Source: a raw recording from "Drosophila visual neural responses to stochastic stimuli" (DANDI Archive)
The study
The authors image neurons of the motion-detection circuit in the optic lobe of living fruit flies during visual stimulation. They alter ion channel expression in single cell types to ask how the timing of excitatory and inhibitory inputs relates to speed tuning in the direction-selective T4 (light edge) and T5 (dark edge) cells.

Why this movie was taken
It is one of many recordings, from control and manipulated flies. By its label (T4T5_GC6f_Mi1) this female is a genetic control: Mi1 driver, no manipulation. T4 and T5 carry GCaMP6f, which brightens as calcium rises; two-photon excitation at 930 nm. Left panel: fluorescence, fixed contrast. Right panel: dF/F against each pixel's 25th percentile in this clip, -34.6% (black) to +421.6% (white), dim pixels damped. The clip covers 0 to 59.69 s, the first 780 of 12762 raw frames, 4 averaged per frame (195 frames, about 0.31 s each; assumes 13 Hz, though the series header says 3 Hz). Smoothed by 1 px, enlarged 2x; scale not recorded. Frames appear already motion-corrected; jumps and black margins can remain, and 6 shifted raw frames were moved back. Bleaching is uncorrected. Stimulus content and times are not stored; stripes or uniform flicker are probably stray stimulus light. The excerpt was not chosen for its content.

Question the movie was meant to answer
Does calcium in T4 and T5 cells of a control fly change during the session, and if so where and when?

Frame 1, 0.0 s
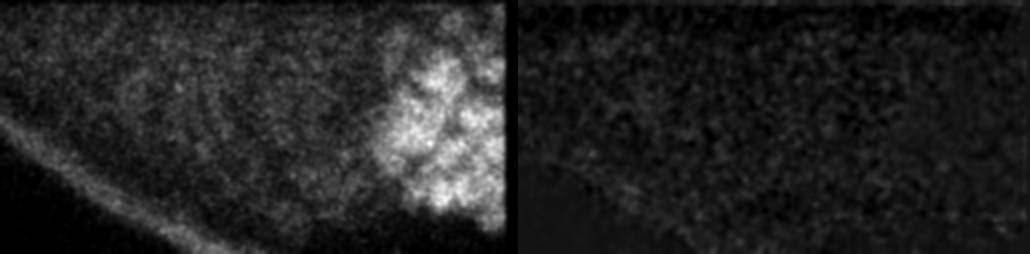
T4 and T5 are the fly's first strongly direction-selective neurons, and here GCaMP6f reports their calcium. Known anatomy places T4 dendrites in the innermost medulla layer (M10) and T5 dendrites in the lobula, while both send axons to the lobula plate, where four layers each carry one preferred direction (PMC5997761). T4 compares spatially offset inputs: excitation from Mi1 and Tm3, with inhibition from cells such as Mi4, C3 and CT1. T5 does the equivalent for dark edges using Tm cells and CT1. The relative timing of these inputs should help set the preferred speed. This control fly has the Mi1 driver but unaltered channels, so it provides the normal response for comparison.

The broad, dim, finely textured area is probably neuropil holding T4/T5 processes, perhaps the lobula plate. The bright lobed mass beside it is probably packed cell bodies, since T4 and T5 somata mingle in the cortex of the lobula plate (PMC4496578). The thin labelled band facing them could be the T4 dendrites in M10, with the unlabelled medulla dark beyond it, though this view cannot confirm any of the three.

The cells appear to be at rest. The bright mass is flat in dF/F, so its brightness reflects indicator amount or resting calcium, not a rise. The close-up of the neuropil shows only speckle at photon-noise scale, with no terminal or layer standing out.

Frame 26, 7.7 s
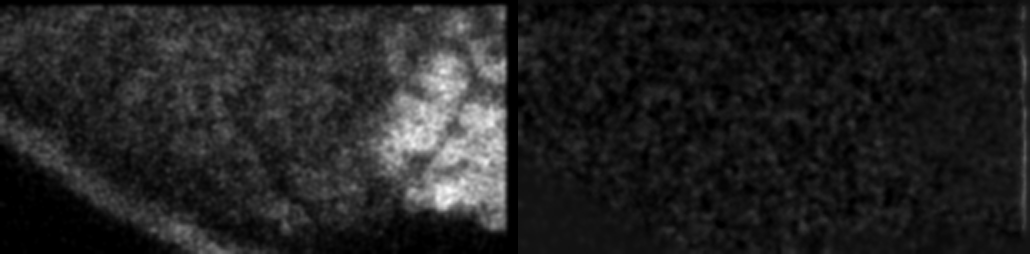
T4 and T5 stay near their resting calcium through most of these eight seconds, after one small, brief event at the very start. At 0.3-0.6 s the marginal band brightens over its full width, by about 60% in its middle stretch, and the neuropil rises faintly with it; both are back down by about 1.2 s. The tissue is in register then, so this is probably a short calcium rise, perhaps a reaction to light coming on as recording starts. Only T4/T5 processes should carry the indicator, so a band that responds is more likely a layer of their arbors than a sheath.

After that GCaMP6f shows no rise in either the bright lobes or the dim tissue, and dF/F keeps only its fine, changing speckle. Either no effective motion stimulus reached the cells in this plane, or their responses were too small to stand out from photon noise.

The tissue shifts sideways for a moment near 1.5 s, which explains the thin dF/F lines along the mass; the lobes keep their arrangement. GCaMP6f is largely kept out of nuclei, yet no consistent rings appear in the mass. That does not rule out cell bodies, because fly optic-lobe somata are small and little cytoplasm surrounds each nucleus, so rings could be lost at this sampling.

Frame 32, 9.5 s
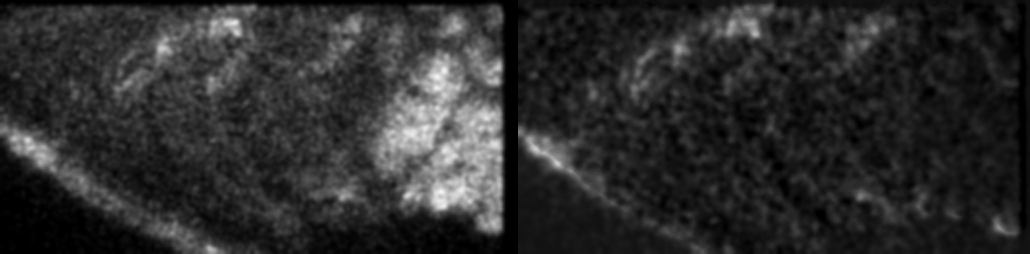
T4/T5 calcium rises for the first sustained time: within about a second, an arc of fine, patchy processes comes up out of the dim neuropil. It emerges faintly at 8.3 s, is clear by 8.9 s and persists, and by 9.5 s further short streaks lie nearer the bright mass. The marginal band joins in, first along its middle stretch from 8.3 s and then strongly at its end away from the mass, where it more than doubles by 9.5 s.

The visual scene is probably brightening at the same moment. Signal in the dark areas that hold no labelled cells, both beyond the band and under the mass, also starts to climb from about 8.5 s, as stray display light would make it. A bright edge entering the field of view would drive T4, whose dendrites form a thin sheet in the innermost medulla, and the band has the shape and behaviour expected of that sheet.

The tissue moves a little too: the clefts in the mass blur, and thin dF/F outlines appear along its edges. The arc starts while the mass still looks almost unchanged, and the band brightens across its whole width, whereas displacement would leave a line on one side only. Calcium is therefore the better reading for both, although the mass's edge signals are displacement.

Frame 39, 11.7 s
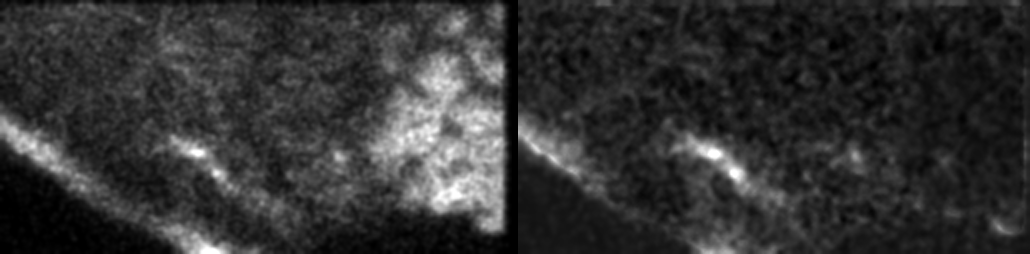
T4/T5 calcium falls in one set of processes and then rises in another, as motion-sensitive arbors would if a visual feature moved across their receptive fields. The earlier arc fades to near baseline by 10.5 s while the bright mass keeps its main clefts, which supports my calcium reading of the arc over a focus shift. At 10.8 s a separate strip begins to light up at its end in the gap between the mass and the marginal band, with a second patch nearer the mass.

The strip's strongest signal then travels away from the mass, step by step along the strip, leaving a dimmer tail; by 11.7 s it has covered about half of the strip's length. The patch nearer the mass moves the same way in parallel. The mass does not move with them, so retinotopic recruitment of neighbouring T4/T5 terminals is likely, although the mass blurs at 11.1-11.4 s. The two sites could be layers preferring different directions, or different retinotopic positions.

The band's far end is brightest near 10.2 s, when the tissue is back in register, so that signal is calcium rather than displacement. Its lower end follows at 11.7 s. The unlabelled dark areas keep brightening, so the display is probably still filling with light, and a band of T4 dendrites would respond to that.

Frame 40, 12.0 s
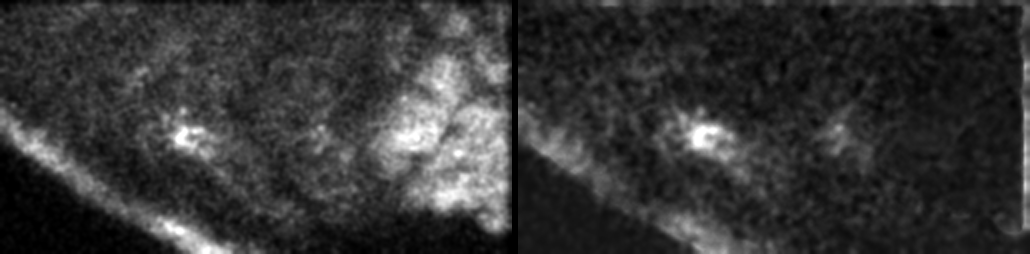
T4/T5 calcium stays high in the strip but is now concentrated farther along it, away from the mass, where two bright beads give way to one compact, broader cluster with a fading tail. Continued recruitment of neighbouring terminals along a retinotopic map would explain this, with the cells just passed clearing their calcium. Each stretch of the strip is bright for only about half a second to a second, a pace that GCaMP6f can follow, so the second bead's sharp drop in 0.3 s need not mean that it left the plane.

The mass is nearly in place and regains sharp clefts, whereas the active site advances about ten times farther than any tissue shift. The patch nearer the mass, now more diffuse, shifts in roughly the same direction as the cluster, as a second layer mapping the same part of the visual field would. Slanting neurites could still distort the picture, but a steady advance at an unchanged pace fits a travelling calcium signal better. The band now brightens strongly along its lower stretch as well, nearly tripling there, and does so across its width, which again favours calcium in T4 dendrites.

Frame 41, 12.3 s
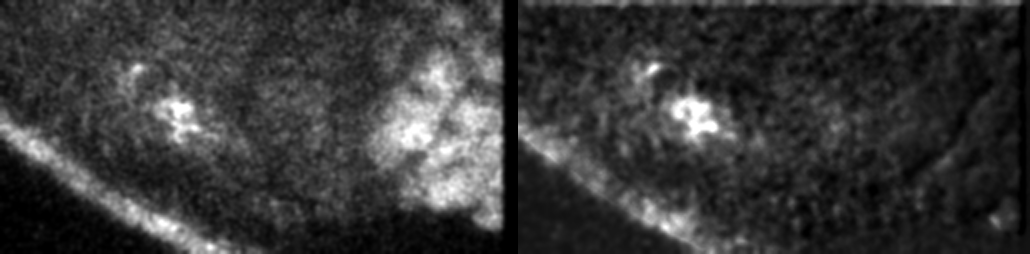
T4/T5 calcium continues to rise farther along the strip, away from the mass. The compact cluster becomes a larger, branched knot of bright beads, and a small hooked process farther along the same line, only faint at 12.0 s, now stands out. The patch nearer the mass meanwhile fades almost to background. Terminals of neighbouring columns being recruited in order, while those passed earlier recover, would produce this sequence, probably as a feature crosses their receptive fields.

The knot advances much more than the mass, whose main lobes move only slightly, so rigid displacement does not explain it. Tilt or a small depth change could still contribute to the knot's shape, because its beads are also sharper and thin dF/F lines on the mass betray residual movement.

The marginal band is now bright along its whole length, at two to three times its resting level. Its lower stretch has joined the far end, and its width is unchanged. If the band is the sheet of T4 dendrites, this is the input side of the same cells, or of their neighbours, responding while terminals in the strip fire; T4 dendrites of every preferred direction share that sheet.

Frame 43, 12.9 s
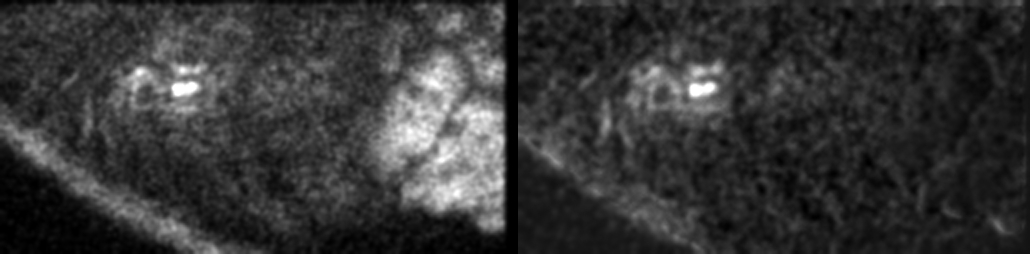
T4/T5 calcium reaches the far part of the strip, shifting across neighbouring, evenly spaced terminals rather than within one moving structure. The knot resolves by 12.6 s into two rows of beads; by 12.9 s the row passed first has faded to a halo, the other remains as a compact bright pair, and a fainter pair lies one spacing beyond it. The hooked process stays almost in place, so the whole field is not sliding. The strip curves here, so the sequence now runs away from the band while still following the same layer. The pace has not changed: the signal has run nearly the whole strip in about two seconds, as it would if an edge crossed a row of receptive fields at constant speed.

Depth drift may add to the detail, because thin processes appear beside the band and a dark-centred ring forms near the hook, perhaps around an unlabelled neurite. It does not account for the orderly progression from site to site.

The band dims along its whole length but keeps its position, which fits T4 dendrites recovering once the edge has passed. A faint patch toward the mass at 12.6 s largely fades.

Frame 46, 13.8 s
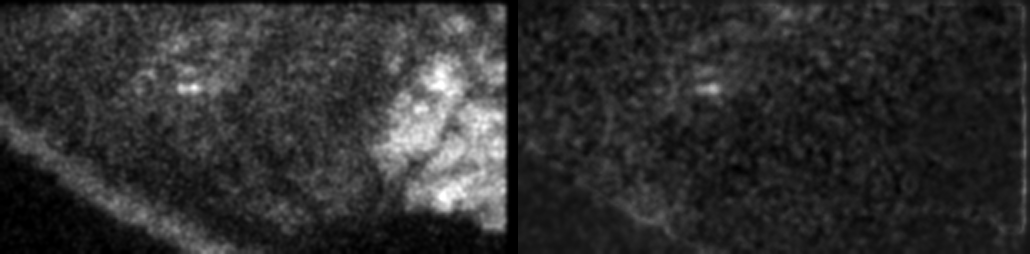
T4/T5 calcium in the active patch falls back toward baseline, and no new row of terminals takes over. The sweep has reached the end of the strip. By 13.2 s the hooked process and the ring beside it have shrunk to a haze, and the bright pair has dimmed to little more than its fainter neighbour. By 13.5 s both pairs are far below their peak. Calcium extrusion and buffering after the motion drive ends would produce this decline.

The pairs stay almost in place as they fade, as terminals clearing calcium should. One pair also partly brightens again at 13.8 s while the other stays faint. That could be a small renewed calcium rise, but a fixed structure drifting out of and back into the focal plane would do the same, and the mass's internal texture and edge lines are still changing.

The band loses most of its signal over the same second, falling from about twice its resting level to a third above it, with a thin edge line on top from displacement. The terminals and the band thus recover together. The unlabelled dark areas do not dim with them, so the display probably stays bright: T4 answers the passing edge, not the lit scene that follows.

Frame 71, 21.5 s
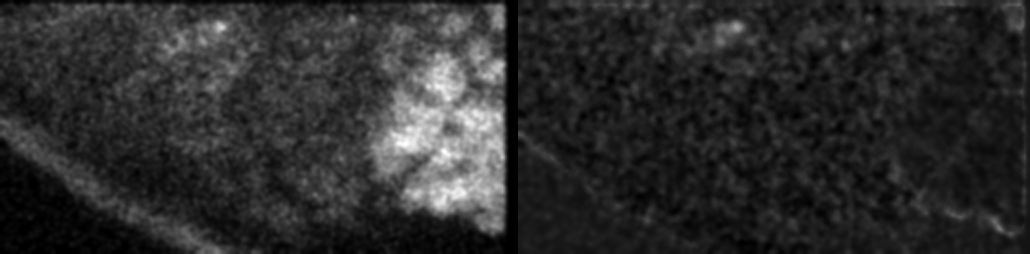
T4/T5 calcium stays low in most of this plane for these eight seconds, although the display probably remains bright: the unlabelled dark areas hold a raised plateau throughout. Motion detectors should behave this way, responding to the passing edge and falling quiet under a steady lit scene. The plateau also lifts the dim neuropil slightly, so its pale cast is partly stray light.

Small groups of processes still switch on briefly. The bright pair fades by 15.1 s, shows weakly at 16.3 and 19.1 s near the same place, and is lost in noise at 17.8 and 20.3 s. These could be leftover or spontaneous responses in a few terminals, though they are barely above noise. The middle of the marginal band also stays a little raised until about 18 s. From 20.9 s a separate compact cluster farther along the neuropil comes up, near a site that also glowed at 15.1 s, and it is still strengthening at 21.5 s while the pair's site is quiet.

At 15.1 s the tissue visibly moved: dF/F lines follow the mass's clefts. The mass's interior otherwise stays flat, with no convincing calcium response.

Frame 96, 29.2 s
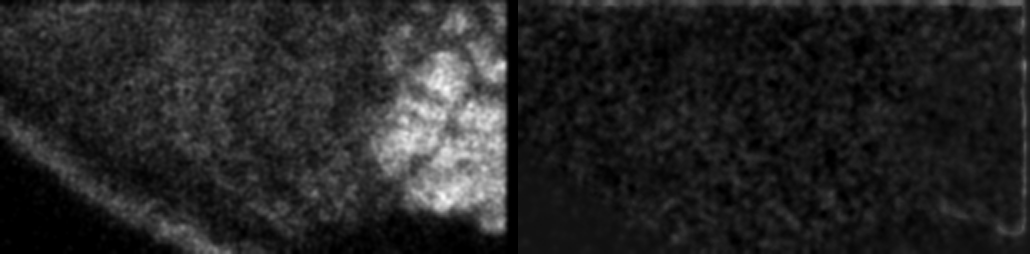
T4/T5 terminals go through a second bout whose sweep repeats the first, then return to rest. At 22.8 s the earlier cluster persists as a streak, while the same strip beside the marginal band lights up at its gap end, together with a compact spot nearer the mass. The peak then moves steadily along the strip, away from the mass, reaching the middle by 24.0 s and the far end by about 25 s. A thin, straight process between strip and band is faintly active at 23-24 s. The route, direction and duration match the first sweep, so the same layer of terminals, with the same preferred direction, is probably being driven again.

The stimulus polarity appears to have reversed, however. Stray light in the unlabelled dark areas falls from about 22 s to its original level by 26 s, as a dark edge clearing the display would make it. The marginal band stays silent this time. Dark edges drive T5, not T4, while both cell types share lobula plate layers, so a silent T4 dendrite sheet with an active terminal layer is what T5 responses should look like here.

At 25.2-25.5 s the tissue shifts sideways, so the many dF/F lines are mostly displacement. From 25.8 s it is back in place and the strip is quiet, apart from a faint patch that is lost by 29.2 s.

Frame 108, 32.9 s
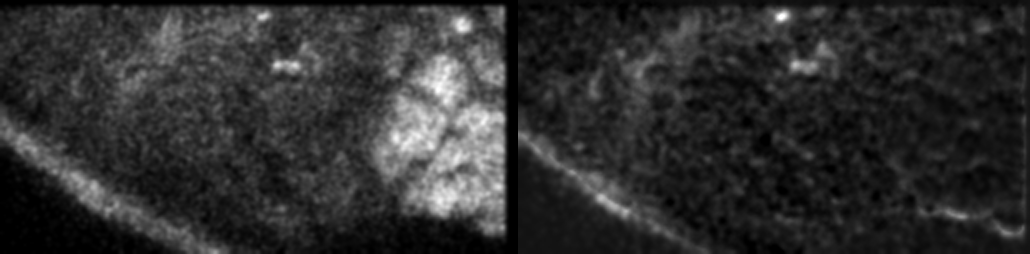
T4/T5 processes rest until 31.7 s, then begin a third bout that opens much like the first. From 32.0 s the middle of the marginal band brightens, doubling by 32.6 s and spreading toward its far end. At 32.3 s a faint strip of neurites rises in the neuropil well away from the mass, and by 32.9 s it has become a patchy arc, with a compact spot and a beaded pair standing well above baseline closer to the mass. Stray light in the unlabelled dark areas starts to climb again, so the display is probably brightening, and T4 should be the cell type driven. The band's return supports its reading as T4 dendrites.

The tissue also moves at 32.9 s: thin dF/F lines follow the outer borders of both band and mass, which fits displacement. The band's rise began before that and fills its width, so displacement does not explain it. The spot lies at the field's edge and could have shifted into view. The pair, well inside previously quiet neuropil, is the better candidate for calcium entry into terminals.

One small, rounded lobe at the mass's edge brightens by about a third from 32.6 s, much more than its neighbours. A single T4 or T5 cell body responding would look like this.

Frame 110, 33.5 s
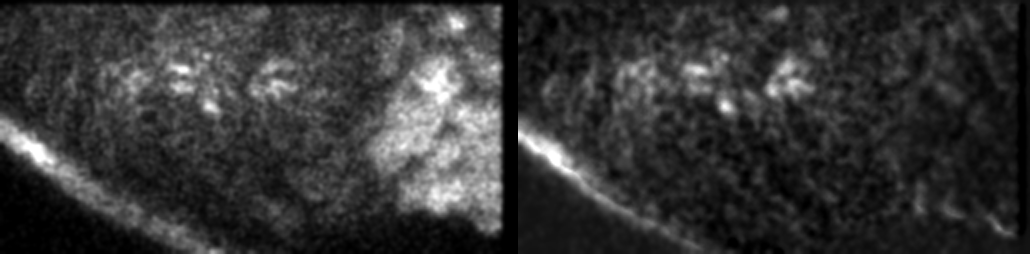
T4/T5 calcium spreads from the beaded pair to neighbouring processes, and then to a second group farther from the mass. At 33.2 s the pair brightens sharply and a row of beads joins it on the side toward the marginal band. By 33.5 s the pair has dimmed while that row persists, and a new cluster of short streaks and one bright bead stands out between it and the arc. Both rows keep their positions as their brightness changes, so terminals probably switch on in turn rather than one structure sliding. The activity starts at the opposite end of the neuropil from the earlier sweeps, which began in the gap between mass and band, so a feature moving the other way is possible.

The band is strongly active across its width, with its peak moving to the end away from the mass and reaching nearly four times its resting level. The tissue has moved by only a fraction of the band's width, so this is calcium, probably in T4 dendrites.

Depth change remains a minor concern: the mass's clefts blur by 33.5 s. The small rounded lobe stays bright and the upper lobes rise more weakly, by a fifth to a half in places; some of this may be refocusing.

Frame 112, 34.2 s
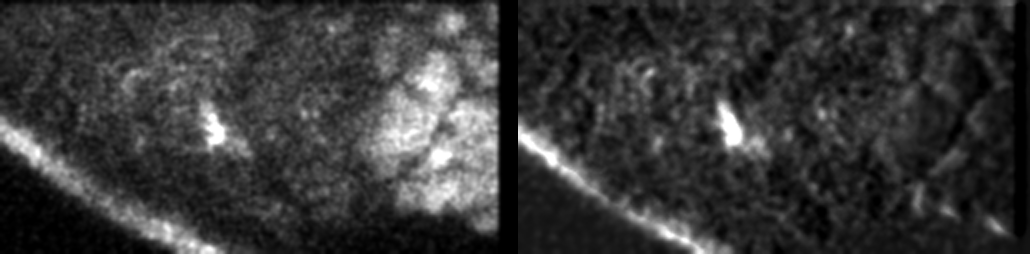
T4/T5 calcium now concentrates in one elongated site, while most of the other active terminals fall back. The small bead seen at 33.5 s becomes a very bright rod by 33.8 s. By 34.2 s the rod has broadened and lengthened, its brightest part advancing toward the gap between mass and band, with a fainter branch pointing toward the mass. Because its other end stays nearly in place, newly active terminals are probably adding on at the leading end, or calcium is filling more of one arbor. Meanwhile the row nearer the mass fades to haze, and the arc and streaks weaken.

The rod lies in a strip parallel to the one used in the first two bouts but nearer the mass, and the advance runs the opposite way. Adjacent lobula plate layers carry opposite preferred directions (front-to-back in layer 1, back-to-front in layer 2; PMC5582866), so a neighbouring T4 layer answering reversed motion would explain both facts.

Tissue movement still adds some distortion: dF/F lines cross the mass, which has shifted sideways, but by much less than the rod's tip advanced. The band's peak also spreads from its far end along its length toward its lower end, as T4 dendrites would when an edge crosses their map.

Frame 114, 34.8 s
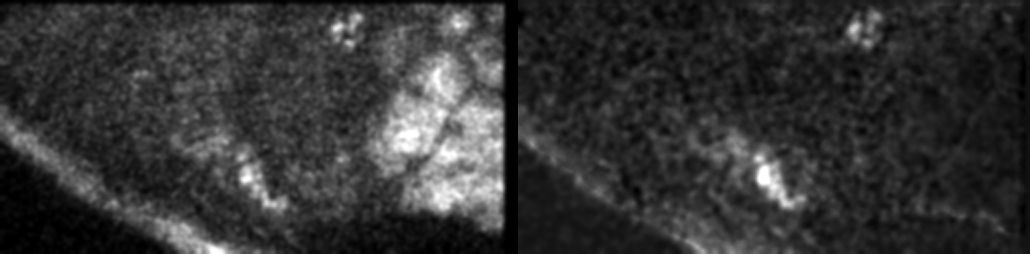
T4/T5 calcium passes onward to neighbouring processes along the neuropil, toward the gap between mass and band. The rod gives way to a chain of beads at 34.5 s. By 34.8 s its original site has faded to haze, while the brightest signal sits farther along and continues into a hooked neurite. The separate beads suggest several adjoining terminals rather than a single filling arbor, and their steady sequence fits a feature crossing ordered receptive fields. The mass shifts far less than this signal, so sliding of the whole tissue cannot explain it.

A second group, next to the mass at the field's edge, grows from a faint spot into a cluster of beads nearly in place, which favours local calcium entry.

The band's activity has moved the same way: its far end is falling while its lower end peaks at 34.5 s, at about two and a half times its resting level, before it too declines at 34.8 s. Dendrites and terminals are thus recruited in a matched order, as expected if the band holds T4 dendrites mapping the same visual field. The small rounded lobe of the mass remains bright although the tissue is settling, which makes refocusing a weaker explanation for it.

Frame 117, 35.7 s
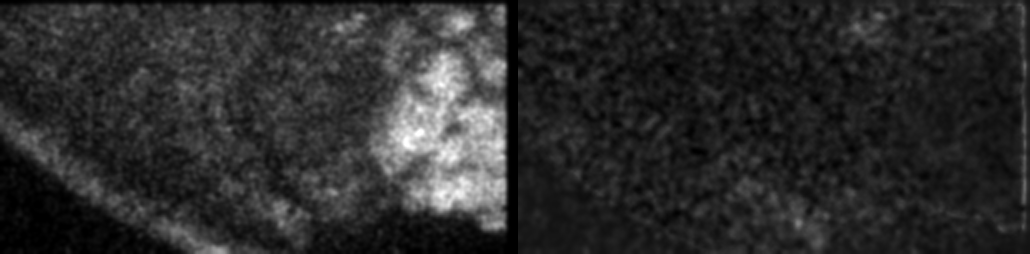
T4/T5 calcium makes its last steps along the strip and then falls at all active sites, ending a sweep that took a little over two seconds. By 35.1 s the hooked chain gives way to a bright rod with a separate bead beyond it, nearer the tissue edge between band and mass. This gap is where the first two sweeps began, so the third has crossed the map in the reverse direction, through a neighbouring strip.

The rod and bead dim at 35.4 s, leaving the glow at the very end of the strip, and nearly vanish by 35.7 s. The cluster by the mass also fades in place, more gradually. Fading without sliding fits calcium being cleared from terminals once motion drive ends. The band loses its signal over the same second, as T4 dendrites recovering from the same edge would.

The display probably stays bright, because the unlabelled dark areas remain raised. Most of the mass's interior changes little, but the small rounded lobe is still well above its earlier level with the tissue back in register. That supports a slow calcium response in one cell body, outlasting the response of the terminals.

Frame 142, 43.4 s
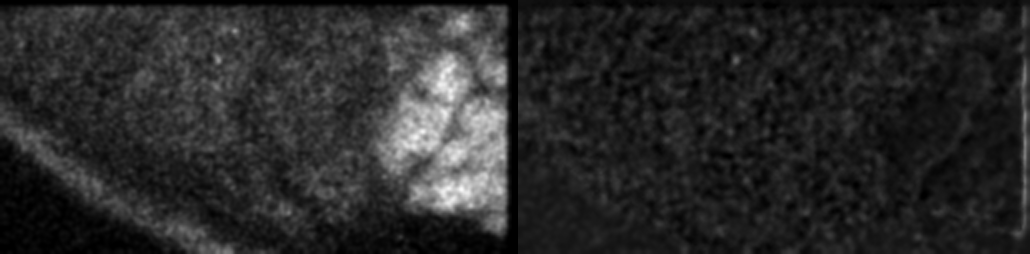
T4/T5 processes fire once more before settling, in a brief late response between 36.6 and 37.8 s. A beaded cluster near the mass lights first, at 36.6-36.9 s; a separate bead and a branched, hooked process farther out peak at 37.2 s, joined by a faint trail in dF/F. The order runs outward from the mass, and the alignment suggests several terminals along one strip of neuropil. The unlabelled dark areas brighten by a further small step at about the same time, so a late increase in display light may have driven it.

Displacement lines on the mass and band at 36.9 s mean a shift in depth could also have exposed part of the strip. The beads are down by 38.2 s, when only a weak remnant of the hook persists, and that is gone by about 39.4 s. The small rounded lobe of the mass also rises again and then falls back by about 39 s, a slower course than any terminal, as a cell body would show.

From 39.4 s the plane stays near rest while the dark areas hold their bright plateau, so a steady lit scene again leaves T4 and T5 quiet. The bouts began roughly 12 s apart, so a repeating drive predicts another at about 44 s; by 43.4 s none has clearly started.

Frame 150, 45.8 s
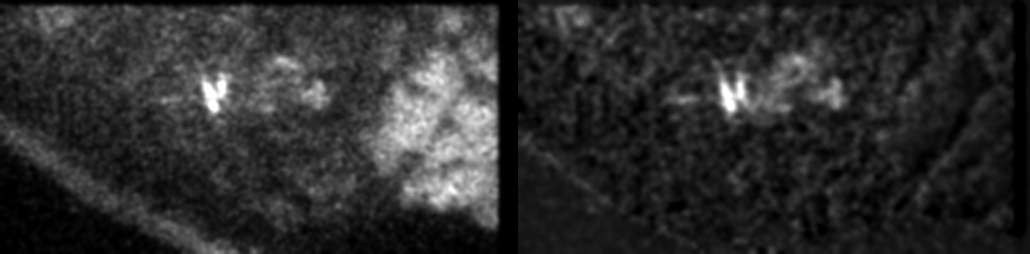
T4/T5 processes begin a fourth bout, about 13 s after the third began and only slightly later than the predicted 44 s. The plane stays at rest through 44.9 s; a faint patch appears at 45.2 s, and by 45.5 s it is a bright beaded streak, with a pair of short rods beside it on the side away from the mass. The repeated interval, roughly 11-13 s, strengthens the case for a recurring motion stimulus.

This time the display is probably darkening: signal in the unlabelled dark areas starts to fall near 44.5 s and drops further by 45.8 s. T5 should therefore be the cell type driven. The marginal band shows only a faint edge line, as T4 dendrites should when the edge is dark, so its silence fits the band being T4 input rather than counting against it.

By 45.8 s the rod pair is much brighter and joined at one end, while the streak falls to haze and a new patch appears nearer the mass. The third bout opened at the same two sites in the same order, so this is probably the same direction of motion carried by dark edges. The patch nearer the mass could belong to a second, parallel layer.

By 45.8 s the mass blurs and the tissue shifts, so refocusing may have altered the shapes.

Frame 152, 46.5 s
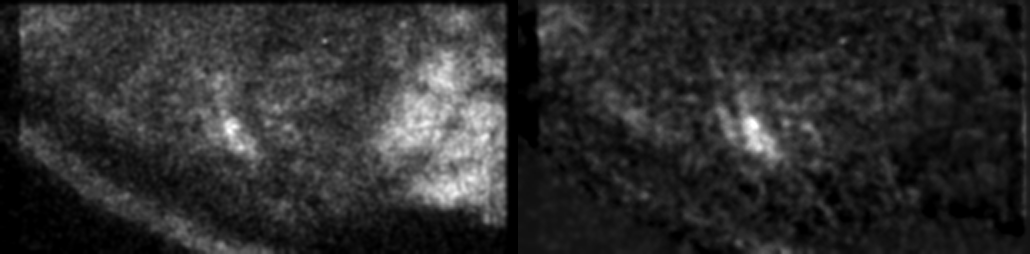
T4/T5 calcium advances along the neuropil toward the gap between mass and band, even though the tissue is moving. By 46.2 s the rod pair gives way to one slanting, beaded neurite with its brightest bead at the end away from the earlier patches, and fine processes fan out on both sides. By 46.5 s these fine processes are mostly lost and a broader, dimmer cluster remains, with a faint parallel streak on the side toward the band. The patches nearer the mass have faded to scattered weak spots.

Neighbouring terminals being recruited while others clear calcium would produce this. The direction is that of the third bout, and the active strip is the same or the one beside it. If the edge is dark this time, T5 terminals would be reusing the layers that T4 used, since the two cell types share layers by preferred direction.

The field jumps at 46.2 s, the mass's clefts blur and the band looks broader, so a depth change probably replaced some fine neurites in the plane. The active site moved several times farther than the mass did, so the jump does not account for the advance. The marginal band stays without a calcium rise, and stray light continues to fall.

